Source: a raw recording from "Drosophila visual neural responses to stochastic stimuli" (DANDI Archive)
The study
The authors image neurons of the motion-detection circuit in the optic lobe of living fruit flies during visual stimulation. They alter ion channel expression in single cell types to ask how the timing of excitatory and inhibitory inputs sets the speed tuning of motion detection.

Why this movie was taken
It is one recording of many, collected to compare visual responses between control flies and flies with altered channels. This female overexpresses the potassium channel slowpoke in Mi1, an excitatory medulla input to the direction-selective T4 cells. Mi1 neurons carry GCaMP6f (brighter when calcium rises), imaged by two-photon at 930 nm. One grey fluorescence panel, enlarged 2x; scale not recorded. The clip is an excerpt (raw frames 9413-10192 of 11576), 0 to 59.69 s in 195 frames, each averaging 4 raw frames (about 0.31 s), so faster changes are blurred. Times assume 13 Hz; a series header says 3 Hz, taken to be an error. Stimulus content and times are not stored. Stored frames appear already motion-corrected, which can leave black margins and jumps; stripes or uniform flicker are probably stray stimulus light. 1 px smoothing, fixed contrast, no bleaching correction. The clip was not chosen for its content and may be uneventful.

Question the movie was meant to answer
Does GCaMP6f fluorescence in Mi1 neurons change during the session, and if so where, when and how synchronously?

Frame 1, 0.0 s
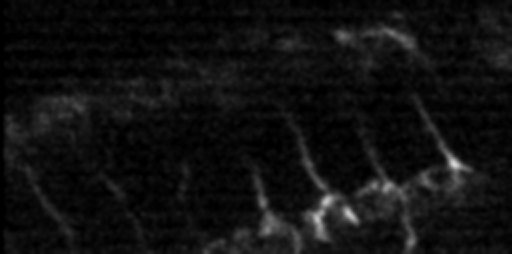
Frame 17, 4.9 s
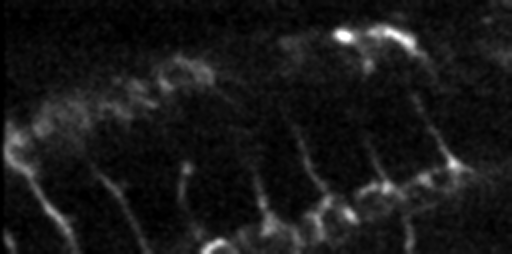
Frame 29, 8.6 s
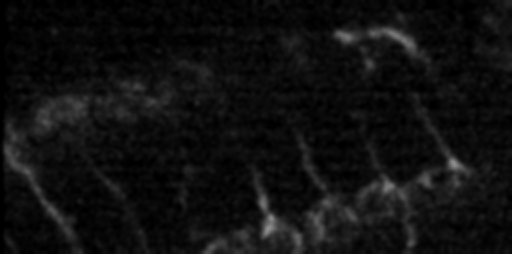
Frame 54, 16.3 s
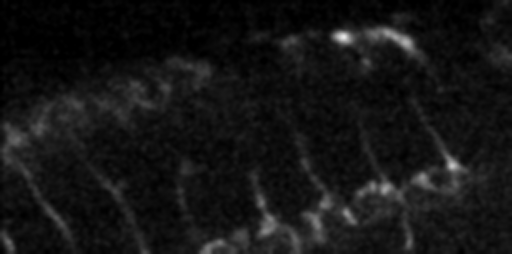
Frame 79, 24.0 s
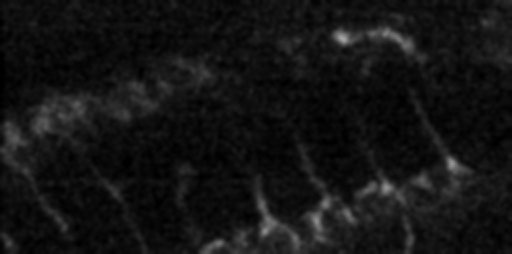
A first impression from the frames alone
Visible structure, not only brightness, alternates with the 5 s epochs. Seen: in stripe-weak periods (4.9, 6.8, 15.1, 35.7, 45.8, 56.6 s) a discrete stub hangs below the terminals, the faint layer has a coiled texture ending in a loop, and the outermost arbor is mostly haze around its basal swelling. In stripe-strong periods (20.3, 30.5, 40.0, 50.8 s) the stub gives way to broad haze, the faint layer is smoother and the outermost branch ring is resolved. The ring is visible even when dim (39.4, 49.2 s) but not in comparably bright stripe-weak frames such as 45.8 s. Inference: a uniform calcium change would scale one fixed shape. Either different Mi1 branches are active in the two epochs, or the brain moves slightly in depth with the stimulus, perhaps through fly movement or eye-muscle contraction. The second reading weakens the notes' arguments against refocusing and could explain part of the antiphase between regions.

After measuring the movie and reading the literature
Overlapping fly neurons take turns, mimicking shape change
In this one fly recording the visible texture does change with a 10-second cycle, and it is best explained by overlapping cells of fixed shape brightening at different times, with no sign of blurring or sideways shift, although a small depth movement could not be tested directly.

Mi1 cells are columnar: a thin neurite joins arbors in separate medulla layers (established knowledge). In one optical section neighbouring arbors can overlap. The first reader saw texture change with the stimulus cycle and asked whether branches take turns or the brain moves in depth. Direct tests (z-stack, red marker, stimulus record) cannot be run, so what follows is indirect and concerns one fly.

The texture change is real. Stripes follow a 10 s cycle, and in three of three named regions strong and weak epochs differ in pattern more than repeats of one kind do.

Three descriptions need narrowing. The stub does not give way: it is visible in the strong average and is equally bright when arch brightness is matched. The outermost ring is not replaced: ring, swelling and neurite scale by 1.7 to 2 over an unchanged halo, and at matched swelling brightness the ring is equal within error, with whole-pattern agreement just outside the usual random range. The haze rises relative to the arch, but its absolute rise is not secure, because epochs overlap and the brightest is a weak one.

Fluctuations show what overlaps. In strong epochs, with the frame mean removed, seven of seven columns have a co-fluctuating patch in the far layer, ordered across it; five of these are free of an edge worry. For the outer column that patch is the haze under the arch, not the arch. Two fixed shapes, learned on alternate cycles, reproduce held-out epochs close to repeat level. These patches are best read as each column's other arbor (inference).

Some results count against this. In weak epochs five of seven columns pass, four clearly in the same place, and the outer column's patch moves to the arch tail. Matched for outer-cell brightness, haze is higher in weak frames. The haze therefore mixes outer-column and arch light, and models fitted on one epoch do not transfer exactly.

Depth movement finds no support but is not excluded. Five of eight neurite segments keep their width to 0.07 px; three are looser but not significantly changed. Brightness ratios are nearly constant along each neurite and differ between neurites, and epochs are aligned within error.

Of five other movies, one clearly and one weakly show regional pattern change; three do not, including the control. Single-plane imaging superimposes neurites, and four-frame averaging after motion correction may hide fast movement.

The source paper was not readable. Mixing of overlapping neurites is a known problem. Why epochs have opposite preferences, and what the arch is, remain untested.

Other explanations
1. Stimulus-locked depth movement or refocusing (about 13% as a main cause; the decisive test, a structural marker or z-stack, cannot be run). AGAINST: 5 of 8 neurite segments differ in width by 0.07 px or less (t 0.4 or less), where 1 px blur would add 0.28-0.39. The other 3 are less tight: n2 +0.54±0.33, cell 2 +0.24±0.16, n187 -0.55±0.38 (t 1.7, 1.5, -1.5), none significant and not all one sign. Strong/weak amplitude is nearly constant along each of 8 segments (outer 2.03, 1.89, 1.86; left 0.44, 0.38, 0.40) but differs between them from 0.4 to 2. Epoch shift 0.08 px, below 0.18-0.34 px between same-type halves; injected 1 px recovered as 0.92. Different columns peak in different strong epochs. FOR: the left margin is 2.09 vs 1.27 px, but depends on brightness; normalised deficit 0.533±0.128 vs 0.497±0.132 is not clearly different. Depth movement that keeps width could scale cells differently and is not excluded.
2. Stray light as haze. AGAINST: adds about 10 raw units everywhere, subtracted per frame.
3. Contrast or signal-to-noise. Explains most of the ring claim and part of the stub's vanishing, not the coil change.
4. Branches of one Mi1 cell taking turns (about 5%). AGAINST: ring, neurite and far patch of a column rise together in strong epochs (7 of 7). Not tested for the arch in weak epochs.
5. Processing: each frame averages 4 raw frames after motion correction, with 1 px smoothing. Averaging could blend sub-0.3 s motion and soften the haze; a single plane projects overlapping neurites together, which is the favoured explanation itself. Neither would by itself create a 10 s pattern reversal. The excerpt is 780 of 11576 raw frames, so persistence is unknown; saturation 0.02% of pixels.

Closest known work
Nearest opened: PMC5823956 (FISSA; passages read). Same: overlapping and out-of-plane neurites mix additively in two-photon calcium images and can be separated by NMF. Differs: mouse cortical cells, not fly columns. Left as new: only this one example in Mi1.
PMC13211874 (passages read): GCaMP6f in Mi1 under two-photon imaging, and cites centre-surround organisation of medulla neurons; nothing on overlapping arbors.
PMC10103069 (passages read): muscles move the retina and shift receptive fields; passages read report no movement of the medulla.
PMC12214772 (not opened; abstract): brain motion confounds fluorescence.

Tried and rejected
Width and shift tests for defocus with injected positive controls: nothing significant. Margin width as a proxy for correction: depends on brightness. Raw region correlations: dominated by shared frame brightness, so frame mean was removed. A haze model of the outer ring alone: insufficient. Single-component scaling: below the repeat level in most comparisons, although it reaches 0.998 in one. Stripe-based epochs in GluClRNAi failed, so its PC2 cycle was used. One registration script failed and was rewritten.

